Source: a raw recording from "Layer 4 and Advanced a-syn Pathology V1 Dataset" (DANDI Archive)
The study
Alpha-synuclein preformed fibrils, which seed Lewy-like aggregates, were injected into mouse primary visual cortex (V1), and neuronal calcium was imaged there in vivo: in layer 4 at 3-6 months, and in another mouse line at an advanced stage of pathology.

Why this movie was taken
It is one of many runs collected to follow V1 activity, and was not chosen for what it shows. It films live Scnn1a-Cre:GCaMP8s mouse 1087, 6 months after injection; the file does not say whether it got fibrils or was a control. The run is labelled DG, read as drifting gratings; stimulus times are not stored. GCaMP8s, mainly in layer 4 excitatory neurons, brightens when they fire; it does not label aggregates. Left: two-photon fluorescence, fixed contrast. Right: same field, dF/F above each pixel's 30th percentile in this clip, 0% (black) to +88% (white); fine speckle is noise, embossed edges are tissue motion. The clip covers 0-59.6 s, raw frames 85-684 of 1500 taken at 10 Hz, 4 averaged per frame (0.4 s each), so fast events are blurred. Frames are rigidly aligned and smoothed; bleaching is not corrected. Scale not recorded; orientation may be rotated or mirrored.

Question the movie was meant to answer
Which cells, if any, change in fluorescence during this visual stimulation run, when, and how are any changes distributed across cells and time?

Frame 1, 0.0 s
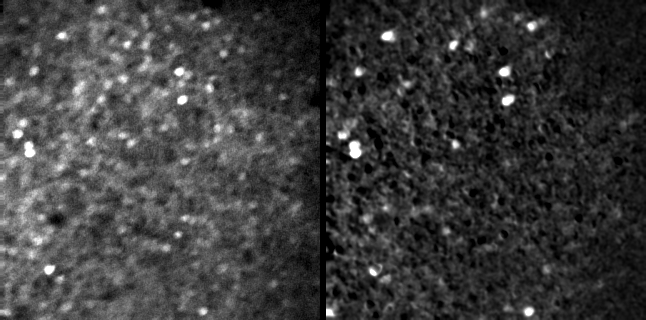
Layer 4 excitatory neurons of mouse visual cortex are firing sparsely as the clip opens: about a dozen compact cell bodies stand far above their own baselines, while most of the population stays near its resting level. These neurons are the main cortical target of visual thalamus. Thalamic drive and recurrent excitation depolarise them, local inhibition keeps them selective, and spikes open voltage-gated calcium channels. GCaMP8s binds the incoming calcium and brightens, then dims as pumps and buffers clear it.

The active cells are scattered, including an adjacent pair near one edge, with quiet neighbours between them. Such salt-and-pepper activity is typical of rodent V1, where nearby neurons often prefer different orientations. The same cells are bright in raw fluorescence and in dF/F, so strong expression alone cannot explain them. The hazy background probably comes from dendrites, axons and out-of-focus somata, and the dark patch among the dimmer cells may be a blood vessel.

If gratings are being shown, different cells should take turns responding. Alpha-synuclein aggregates could disturb that by making neurons silent or overactive, but this animal's treatment is unknown and aggregates are unlabelled. One frame cannot tell a stimulus response from spontaneous firing.

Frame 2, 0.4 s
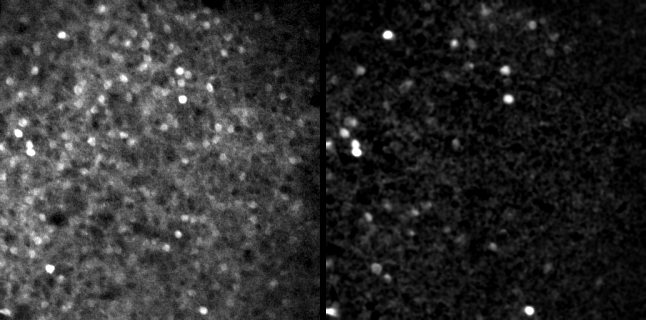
The same small set of layer 4 neurons keeps its calcium high, with no clear new recruitment. The touching pair, two upper cells, another upper cell and one near the lower edge remain far above baseline. GCaMP8s signals often fall substantially within a few hundred milliseconds of a brief spike burst, so these cells are probably still firing or were driven hard just before; 0.4 s cannot separate the two.

Several weaker cells fall toward baseline, which could be calcium clearance after firing stopped. However, the whole tissue sharpens and the diffuse dF/F drops at the same moment, so the brain probably moved back into focus, and those declines are not secure.

The earlier count of about a dozen active cells was probably too high: the lower cell with a crescent-shaped signal stays bright in raw fluorescence but now shows only modest dF/F, suggesting high resting fluorescence, from strong expression or persistently raised calcium, plus movement.

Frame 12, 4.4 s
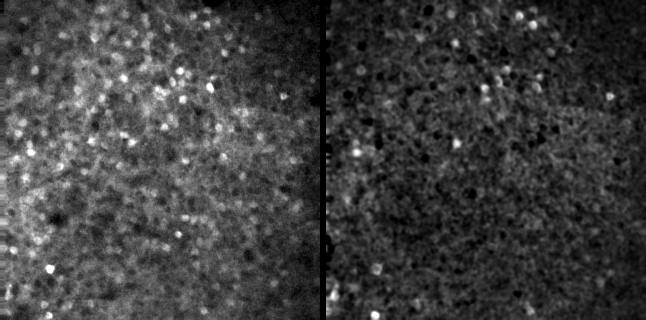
The layer 4 cells that were active at the start are shutting down one by one. In the touching pair, one neuron fades within about a second while its partner stays high until 3.6 s. The upper-left and lower-edge cells dim over roughly 2 to 4 s, beginning while the surrounding tissue stays in the same plane, so much of this is genuine calcium clearance. A fall this slow, compared with the usual GCaMP8s decay after a brief burst, suggests firing wanes rather than stops at once. The separate timing points to cell-by-cell control by drive and inhibition, not a common switch-off.

Another upper-left cell rises and fades around 1.6-2.4 s. A small group near the top edge gains signal gradually, probably from new firing.

From 4.0 s the brain shifts, and by 4.4 s dark cell-shaped holes and a lifted background mark the dF/F. Cells appearing only then, such as those in the upper middle, may be bodies newly in the focal plane. A second lower-edge neuron, to the left of the fading one, goes from baseline to very bright in the same 0.8 s, in raw fluorescence as well; it far exceeds the displacement pattern and is a better candidate for firing. The shift could reflect the mouse moving; it also makes the final dimming of the starting cells uncertain.

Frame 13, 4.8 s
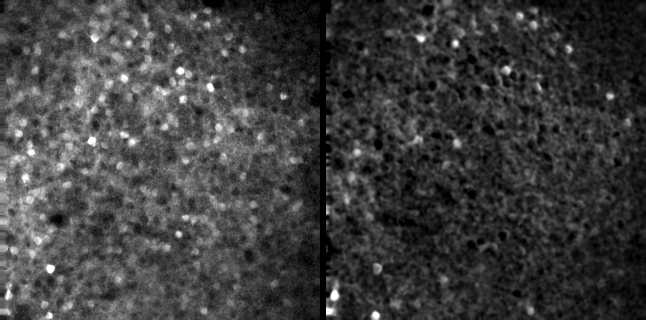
The imaged layer of cortex is still being displaced, so most of the apparent switching between layer 4 neurons here is probably a change in which cell bodies lie in the focal plane. The three upper-middle cells that appeared at 4.4 s lose most of their signal together within 0.4 s, while dark cell-shaped holes and one-sided rims persist around them. GCaMP8s could fall substantially in that time, but their joint appearance and loss during movement supports the earlier suspicion that they were not a firing ensemble.

A few neurons keep whole, rounded signals: one beside that vanished group, one upper-left cell, one in the mid-field and one at the lower edge. These are better candidates for sustained calcium. Another upper-left neuron brightens in both raw fluorescence and dF/F, possibly a new spike burst, though refocusing could also do this. The crescent on a mid-left cell looks like displacement. No population-wide response is evident.

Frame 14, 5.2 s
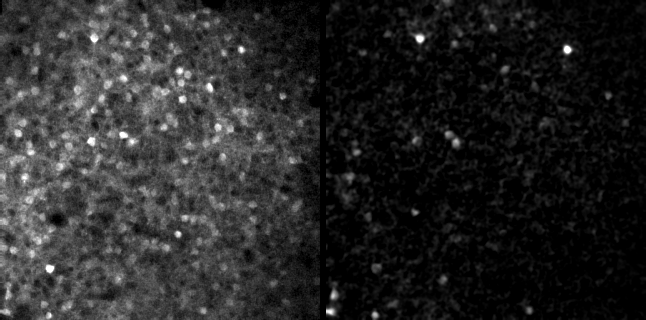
With the cortex settling back into its usual focal plane, sparse layer 4 firing can be read again: the dark cell-shaped holes, one-sided rims and raised background vanish together. Against this quiet baseline, two well-separated neurons stand out. One upper-right cell brightens sharply in both raw fluorescence and dF/F, and one upper-left cell strengthens further. Because most cells lose dF/F as the tissue settles, these opposite changes are probably new calcium entry from spike bursts, though refocusing may add to them.

In the mid-field, a neuron touching the already active one also gains a rounded signal, so the two are now raised together. That could reflect shared input, but a single coincidence cannot show it.

The cell beside the vanished group and another upper-left cell drop along with the movement pattern, so my earlier case for sustained calcium in them was too strong. The lower-edge neuron that appeared at 4.4 s declines more gradually and is still above its surroundings, as expected for calcium being cleared after a burst.

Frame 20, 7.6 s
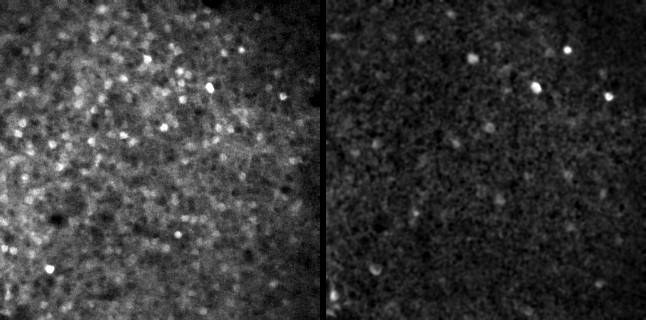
Layer 4 is handing activity from one sparse set of neurons to another. The upper-left neuron holds its calcium until about 5.6 s, then fades to a faint remnant by 6.8 s, as expected when firing wanes and calcium is cleared. The upper-right neuron stays far above baseline throughout, through a brief jolt of the tissue at 6.0 s, so its signal is probably sustained by continued spiking rather than refocusing.

New cells join at different times. A lower-left neuron brightens briefly around 6.4–6.8 s. An upper-right neuron climbs stepwise from 6.8 to 7.6 s, an upper-middle one jumps at 7.2 s and then eases, and one near the right edge follows. The last three also brighten in raw fluorescence, favouring new spike bursts.

Their near-coincidence could reflect a stimulus change, but spontaneous activity fits too. The diffuse rise in dF/F by 7.6 s may be neuropil calcium from broader input, or a slight focus shift. In the mid-field pair, one cell fades before its partner, weakening the case for shared input.

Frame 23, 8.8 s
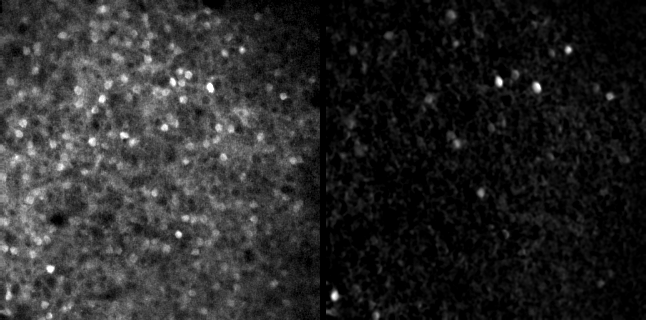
Layer 4 keeps rotating its activity through single cells. The upper-middle neuron is nearly back to baseline by 8.0 s. Another upper neuron then jumps between 8.0 and 8.4 s, in raw fluorescence as well as dF/F, as expected for a strong new spike burst. Its neighbour toward the right, the one that climbed at 6.8-7.6 s, stays strongly raised, and the separate upper-right neuron active since 5.2 s remains high while declining, so both probably received repeated spikes. The right-edge cell declines from 8.0 s, while a neuron at the lower-left edge stays strongly raised.

In the mid-field, two touching cells rise together at 8.0 s. One fades first and its partner peaks at 8.4 s before dimming, so any shared input does not fix their firing duration. A cell below them grows into a compact signal by 8.8 s. The lower-edge neuron that fired at 4.4 s rises again, more weakly, at 8.4 s.

The diffuse dF/F falls in cell bodies and neuropil alike, with the same cells remaining in focus, so the rise at 7.6 s was not a displacement. Shared weak activity is possible; neuropil calcium in mouse V1 is coherent over hundreds of micrometres (PMC5519560). A change in collected light is not excluded.

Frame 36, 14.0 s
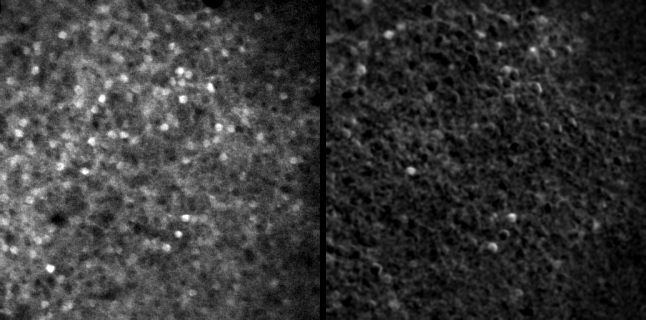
Layer 4 falls nearly quiet here before the tissue moves again. The upper-right neuron raised since 5.2 s loses most of its calcium by 9.6 s and keeps fading. A different upper-right neuron, the one that climbed at 6.8-7.6 s, holds about half its peak from 9.6 to 12.0 s and is almost at baseline by 13.2 s, so its firing probably tapered. Its upper neighbour clears by about 10.8 s, as after one burst, with only a modest return at 12.4 s.

The right-edge neuron rebounds by 10.4 s in raw fluorescence and dF/F, stays high at 11.2 s and falls by 12.4 s: probably a second bout of spiking. A mid-field cell peaks near 11.2 s and an upper-left one near 12.4 s, so single cells still take turns, with no onset shared across the field. The lower-edge neuron rises briefly for a third time at 12.8 s. Its three turns, at 4.4, 8.4 and 12.8 s, are about 4 s apart, which could reflect a repeating stimulus, but three are too few to be sure.

By 14.0 s, cell-shaped holes and rims mark renewed displacement. One mid-left neuron gains a compact signal in both measures, a plausible new burst; two lower cells also brighten, but refocusing could explain all three.

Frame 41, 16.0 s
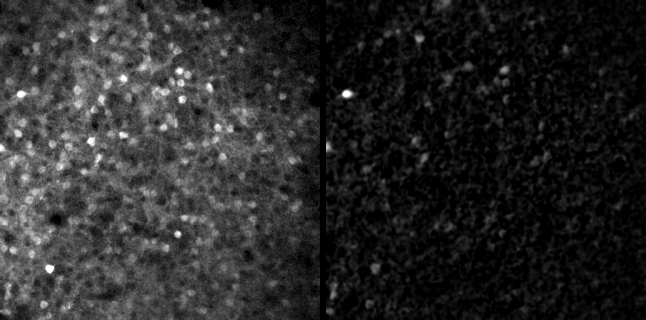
Layer 4 produces its clearest local co-activation so far, then returns to single-cell firing. At 14.4 s three neighbouring neurons near the left edge, two of them touching, jump together in raw fluorescence and dF/F. They still stand out at 14.8 s, after the tissue has settled, then fade to near baseline by 15.6 s. That fast rise and roughly one-second decay fit a shared brief spike burst, probably from common thalamic or recurrent input, although the concurrent movement may inflate the peak.

Other cells follow separately. One neuron in the upper-middle group peaks around 14.8–15.2 s and then dims. A cell above the left-edge trio begins rising at 15.2 s, peaks at 15.6 s and remains strongly raised at 16.0 s, while a neuron at the very edge brightens at 15.6 s and is already falling. Most of the population stays quiet.

The mid-left cell and the two lower cells from 14.0 s weaken as the tissue settles, so calcium clearance and refocusing remain hard to separate there.

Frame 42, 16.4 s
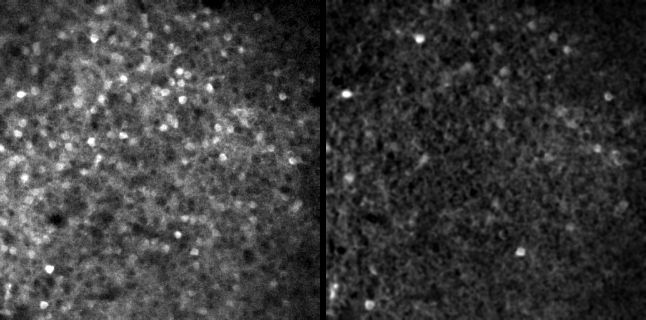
Several well-separated layer 4 neurons gain calcium within one 0.4 s step. The clearest is a lower-middle neuron that goes from baseline to a compact, strong signal and becomes newly visible in raw fluorescence, so a spike burst is likely. The upper-left neuron, already modestly raised, strengthens sharply, and one near the lower-left corner and another along the left side also brighten in both measures. The cell above the earlier left-edge trio stays high, probably still spiking or clearing slowly, while the neuron at the very edge continues its fall.

Diffuse dF/F also rises by about 15% across the field, in cell bodies and neuropil alike, with most cells still in focus. Displacement is therefore at most a small part of it. The rise is somewhat stronger on the right, as broad neuropil input would give, although a change in collected light could contribute; the weaker gains among right-side cells ride on it and are not secure. The scattered, near-simultaneous bursts could reflect a common stimulus or state change, but one step cannot establish that.

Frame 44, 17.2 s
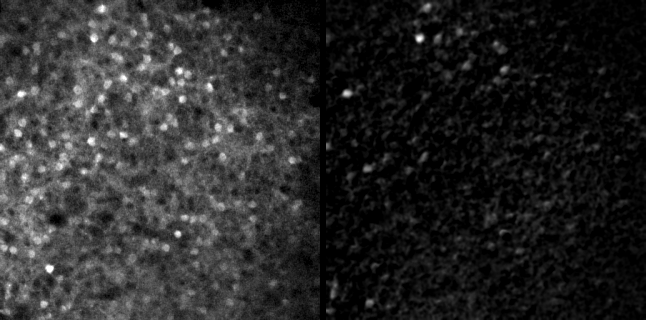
Layer 4 drops back to a few active neurons after the scattered rise at 16.4 s. The lower-middle neuron dims at 16.8 s, largely along with the diffuse signal, and is near baseline by 17.2 s, as expected after one short spike burst. The upper-left neuron stays strongly raised, so it is probably still spiking, while the cell above the earlier left-edge trio dims but remains active. The lower-left-corner neuron holds or gains signal at 16.8 s before fading, so these cells do not share one time course.

The weak right-side signals sink with the diffuse dF/F while the focal plane stays matched. That fits a broad shared rise, perhaps of neuropil calcium, better than a distinct ensemble there or a displacement.

Against this darker background, a neuron at the top edge brightens in raw fluorescence and dF/F by 17.2 s, a plausible new burst. An upper-middle cell stays modestly raised, and a mid-left cell gains a weak signal that could be a small burst or slight movement.

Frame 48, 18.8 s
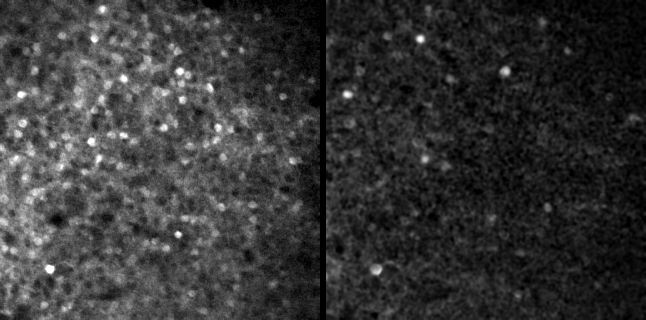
Layer 4 keeps a few neurons active while others take short, staggered turns. The upper-left neuron stays far above baseline throughout, peaking near 18.0 s, so repeated spiking is probably renewing its calcium. The cell above the earlier left-edge trio also remains raised, while the top-edge neuron holds its signal to 18.4 s, then fades.

Single cells join at 18.0 s, when the tissue is relatively steady: one near the upper right, one among the upper cells and one right of the lower midline. These are good candidates for brief spike bursts, and all are weaker by 18.8 s. A mid-left neuron climbs from 17.6 s, peaks at 18.4 s and then falls. The upper-middle cell, only modestly raised before, jumps at 18.8 s in both measures, suggesting a new burst.

Embossed edges at 18.4 s mark a brief sideways movement. The diffuse rise that remains at 18.8 s is shared by cell bodies and neuropil and comes with sharp, well-matched cells, so the late gains are more secure than the background suggests. The lower-left neuron that is very bright at rest rises well beyond this diffuse change, probably with real calcium entry despite its crescent-like shape.

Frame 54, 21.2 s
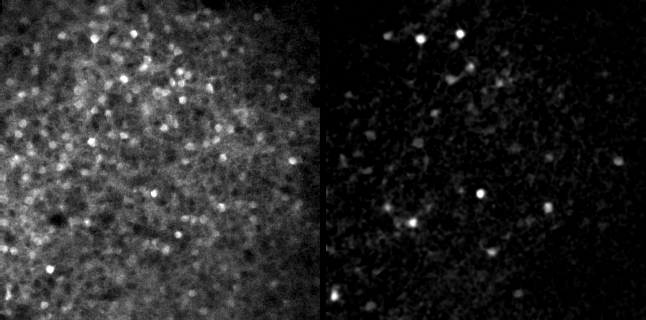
Layer 4 swaps most of its active neurons here and makes its largest recruitment so far outside the displaced frames: at 20.8 s the number of strongly raised cells more than doubles, scattered across the field. The long-active upper-left neuron fades from 19.2 s and is near baseline by 20.4 s, so its firing had lapsed. It then jumps back at 20.8 s, just as an upper neuron to its right switches on. Both stay high at 21.2 s and brighten in raw fluorescence, favouring new spike bursts, perhaps with shared input. A cell beside the upper-left one follows a different course, peaking around 19.6–20.4 s while its neighbour is quiet.

A mid-field neuron climbs from 20.0 s to a strong peak at 20.8 s, the lower-left-corner cell builds over about a second, and two lower cells strengthen by 21.2 s. Meanwhile the cell above the left-edge trio clears its calcium. The diffuse signal is raised at 20.0–20.8 s, but the same cells stay in focus and the new signals outlast it. Near-simultaneous onsets in many separate cells could reflect a new stimulus, a change in brain state or recurrent spread.

The bright lower-left neuron stays raised to 20.0 s, then fades by 21.2 s.

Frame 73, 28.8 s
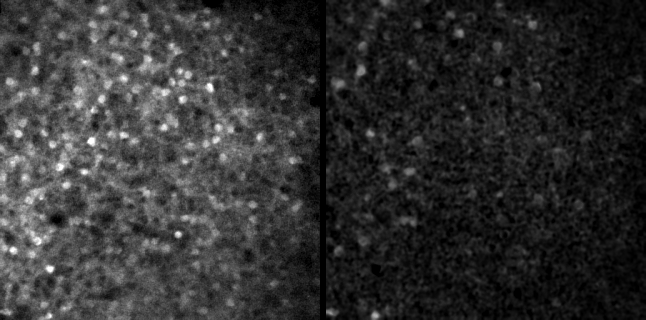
Layer 4 carries its recruitment to a peak at 21.6–22.4 s, with about 20 cells raised together, then falls to one of its quietest states. Two neighbouring mid-left neurons begin rising together at 21.6 s in raw fluorescence and dF/F; one peaks at 22.4 s and the other at 22.8 s, and both have fallen by about half at 23.6 s. Fine threads leave them and an upper cell, probably dendrites carrying calcium. That upper cell peaks at about 22.0 s, and its neighbour jumps at 23.6 s as it fades. Upper-right cells also join briefly. The coincidence is too widespread for independent firing alone and suggests common drive or recurrent excitation.

The two upper neurons that switched on together separate: the right one has lost over half its signal by 22.4 s, its partner only by 23.6 s, so any shared input did not set their firing duration. The mid-field neuron declines gradually to 24.8 s, while a left-side cell stays raised to 24.8 s, when another below it is strong. At 24.8 s a diffuse signal without clear cell bodies covers the right half, which is probably neuropil calcium.

By 26.4 s only weak signals remain. The diffuse rise by 28.8 s is shared by cells and neuropil, with the plane unchanged. The lower-edge neuron fires at 24.8 and again at 28.4–28.8 s, still about 4 s apart, and an upper-left cell begins to rise.

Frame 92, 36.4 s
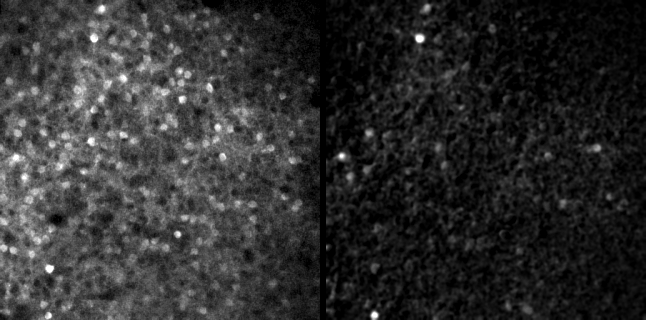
Layer 4 leaves its quiet spell with separate single-cell bursts, plus one possible local co-activation. The upper-left neuron that had begun to rise at 28.8 s peaks at 29.6 s, is still strong at 30.0 s as the diffuse signal collapses, and has largely dimmed by 31.2 s: a burst independent of the background.

At 31.2 s three neurons along the right edge stand out together in both measures and have mostly cleared by 32.8 s, as after a short burst with common input, although slight tissue motion clouds their onset. By 32.8 s a left-edge neuron and two mid-left ones are strong. The first stays intermittently high through 36.4 s, probably renewed by spiking, while one mid-left cell drops to a modest signal by about 34.4–34.8 s.

At 35.2 s the diffuse signal rises by about 15% with a threadlike texture while cells stay in focus, so calcium in dendrites and axons is plausible. A small mid-field cell brightens with it and outlasts it to 35.6 s. At 36.4 s an upper-left neuron, the same one that was active at 16.0–19.2 and 20.8–23.2 s, jumps sharply in both measures. The lower-edge neuron fires at 32.4 and 36.4 s. Its repeated 4 s spacing now makes a cyclic input, possibly the visual stimulus, more likely than chance bursts.

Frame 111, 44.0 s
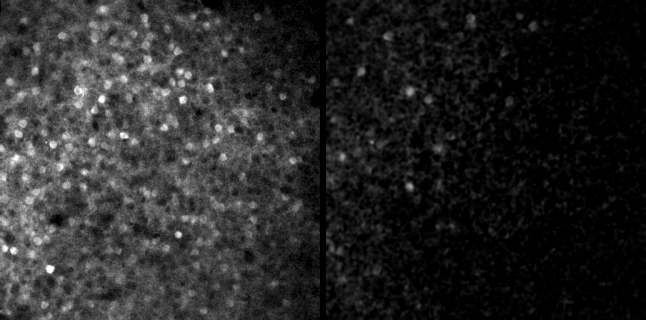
Layer 4 passes through sparse activity here, then recruits scattered neurons, including another local pair. The lower-edge neuron loses most of its calcium by 37.6 s; the upper-left one has fallen by about half then and clears by 38.8 s. A mid-left neuron takes over in both measures, holds through 38.8 s and clears by 40.8 s. The field is nearly silent at 38.8 s, partly because cell bodies and neuropil all dim by about 10% for a moment. A similar, smaller dip at 41.6 s makes that time look quieter than it was, since several cells still stand above their surroundings.

A lower-left-edge cell peaks at 40.0 s, just as the lower-edge neuron fires again 4 s after its last turn. An upper-right neuron has a smaller, separate turn at 41.6 s.

By 42.8 s two neighbouring upper-left neurons, a mid-field cell and one left of and below it are raised together, and the lower-left-edge cell fires again, now with the neuron touching it. By 44.0 s the lower-left pair and the mid-field cell have mostly faded, while the others persist more weakly, so any shared input did not fix response duration. Fine threads around the upper-left pair could be dendrites. Diffuse signal at 42.8 and 44.0 s is clearly higher on the left than the right, in an unchanged focal plane, so local neuropil input is the likelier source.

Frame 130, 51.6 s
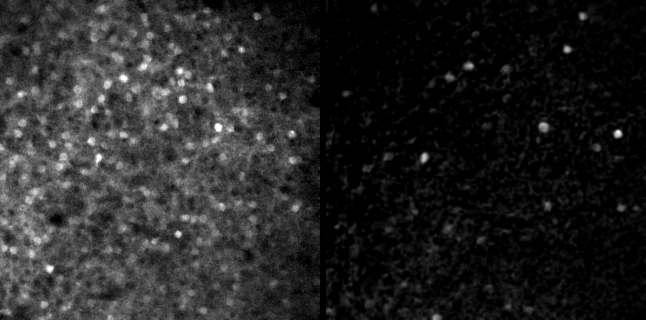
Layer 4 passes activity from scattered left-side neurons to a set that, by the end, lies largely on the right. The upper-left pair has mostly cleared its calcium by 45.2 s, and the cell left of mid-field by 46.4 s. Another upper-left neuron, faint at 44.0 s, is then strongly raised; it stays up through 49.2 s, probably renewed by spiking, and is gone by 50.4 s.

At 49.2 s a mid-field neuron and a left-side one stand out, then clear within about 1.2 s, as after short bursts. A bottom-edge neuron holds from 48.4 to about 51 s before fading. The lower-edge neuron is weak around 44.8 s, then fires clearly at 48.8 s, still in step with its 4 s spacing. The diffuse rise at 48.0–49.2 s comes with the plane unchanged and ends strongest over the lower left, so regional neuropil input is more likely than a focus shift.

At 50.4 s a far upper-right neuron and a right-edge one switch on together, and a second upper-right neuron follows at 50.8 s; all are still raised at 51.6 s. The elongated cell left of mid-field peaks at 50.8–51.2 s, with a thin process probably being a dendrite, and is already easing as a mid-right cell strengthens at 51.6 s. Shared drive is possible, but onsets and durations remain staggered.

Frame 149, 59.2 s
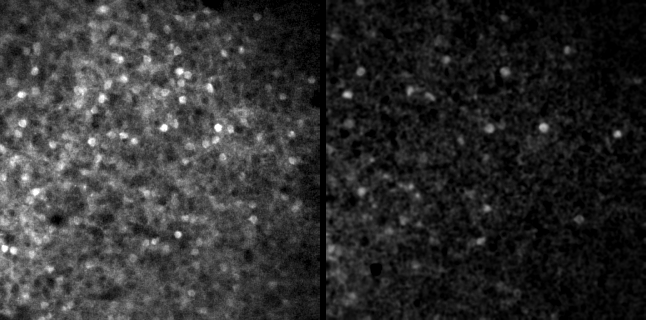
Layer 4 quickly loses the right-weighted activity of 51.6 s, then fires through small, changing sets. The upper-right, mid-right and right-edge neurons have dimmed by 52.8 s, while the elongated cell clears later. Two lower-left cells are strong near 52.4–52.8 s; one is the lower-edge neuron, which fires again at 52.0 and 56.8 s. The touching pair at the lower-left edge that fired together at 42.8 s jumps together again at 55.6 s and fades over about a second, supporting shared input to these two cells. A lower-middle neuron flashes at 53.6 s.

The field repeatedly dips below baseline from about 54 to 58 s, by up to 17%. Cell bodies and neuropil dim together and the same cells stay in focus, so a focal shift is unlikely; lower shared activity or a change in collected light could do this, and it may hide weak firing. From 58.4 s the visible cells begin to change, a sign of movement, so the mid-right, right-edge and upper-right cells raised at 59.2 s may combine renewed firing with refocusing.

The very bright lower-left neuron fades from about 50 s and has lost at least 40% by 54–58 s, while its neighbours and its own outline hold steady. That points to a change in this cell, probably falling calcium, more than to loss of focus. Its high "resting" signal therefore was not expression alone.

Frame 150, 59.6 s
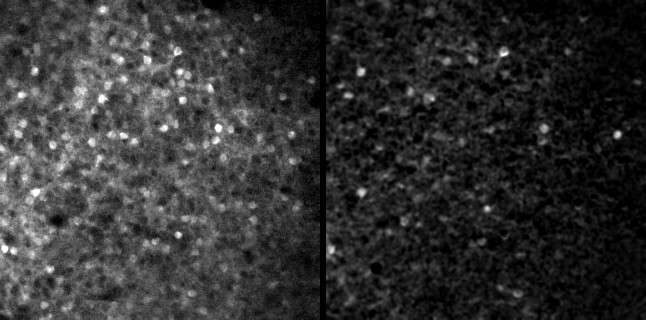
Layer 4 ends the clip as it has run throughout, with single neurons trading places, though the tissue is moving again. One upper neuron jumps within 0.4 s in both measures as a ring-shaped body with a thin process reaching from it, probably a proximal dendrite. The ring fits GCaMP8s being largely excluded from the nucleus. A spike burst carrying calcium into soma and dendrite is likely, but the uneven rim means refocusing may add to it.

The mid-field neuron and another upper one fall almost to baseline in the same step, a loss that displacement, marked by scattered dark holes, may exaggerate. The mid-right and upper-right cells also dim, while the right-edge cell stays high, so their shared rise at 59.2 s did not lead to a shared time course. Two left-side neurons strengthen, a plausible sign of continued firing.

Across the minute, most activity is sparse and staggered, with one large recruitment near 22 s and brief local co-activations. One lower-edge neuron is the exception: it rose about every 4 s from 4.4 to 56.8 s. Such steady timing suggests a repeating stimulus cycle, but without stimulus times this cannot be confirmed, nor can most other bursts be assigned to gratings.

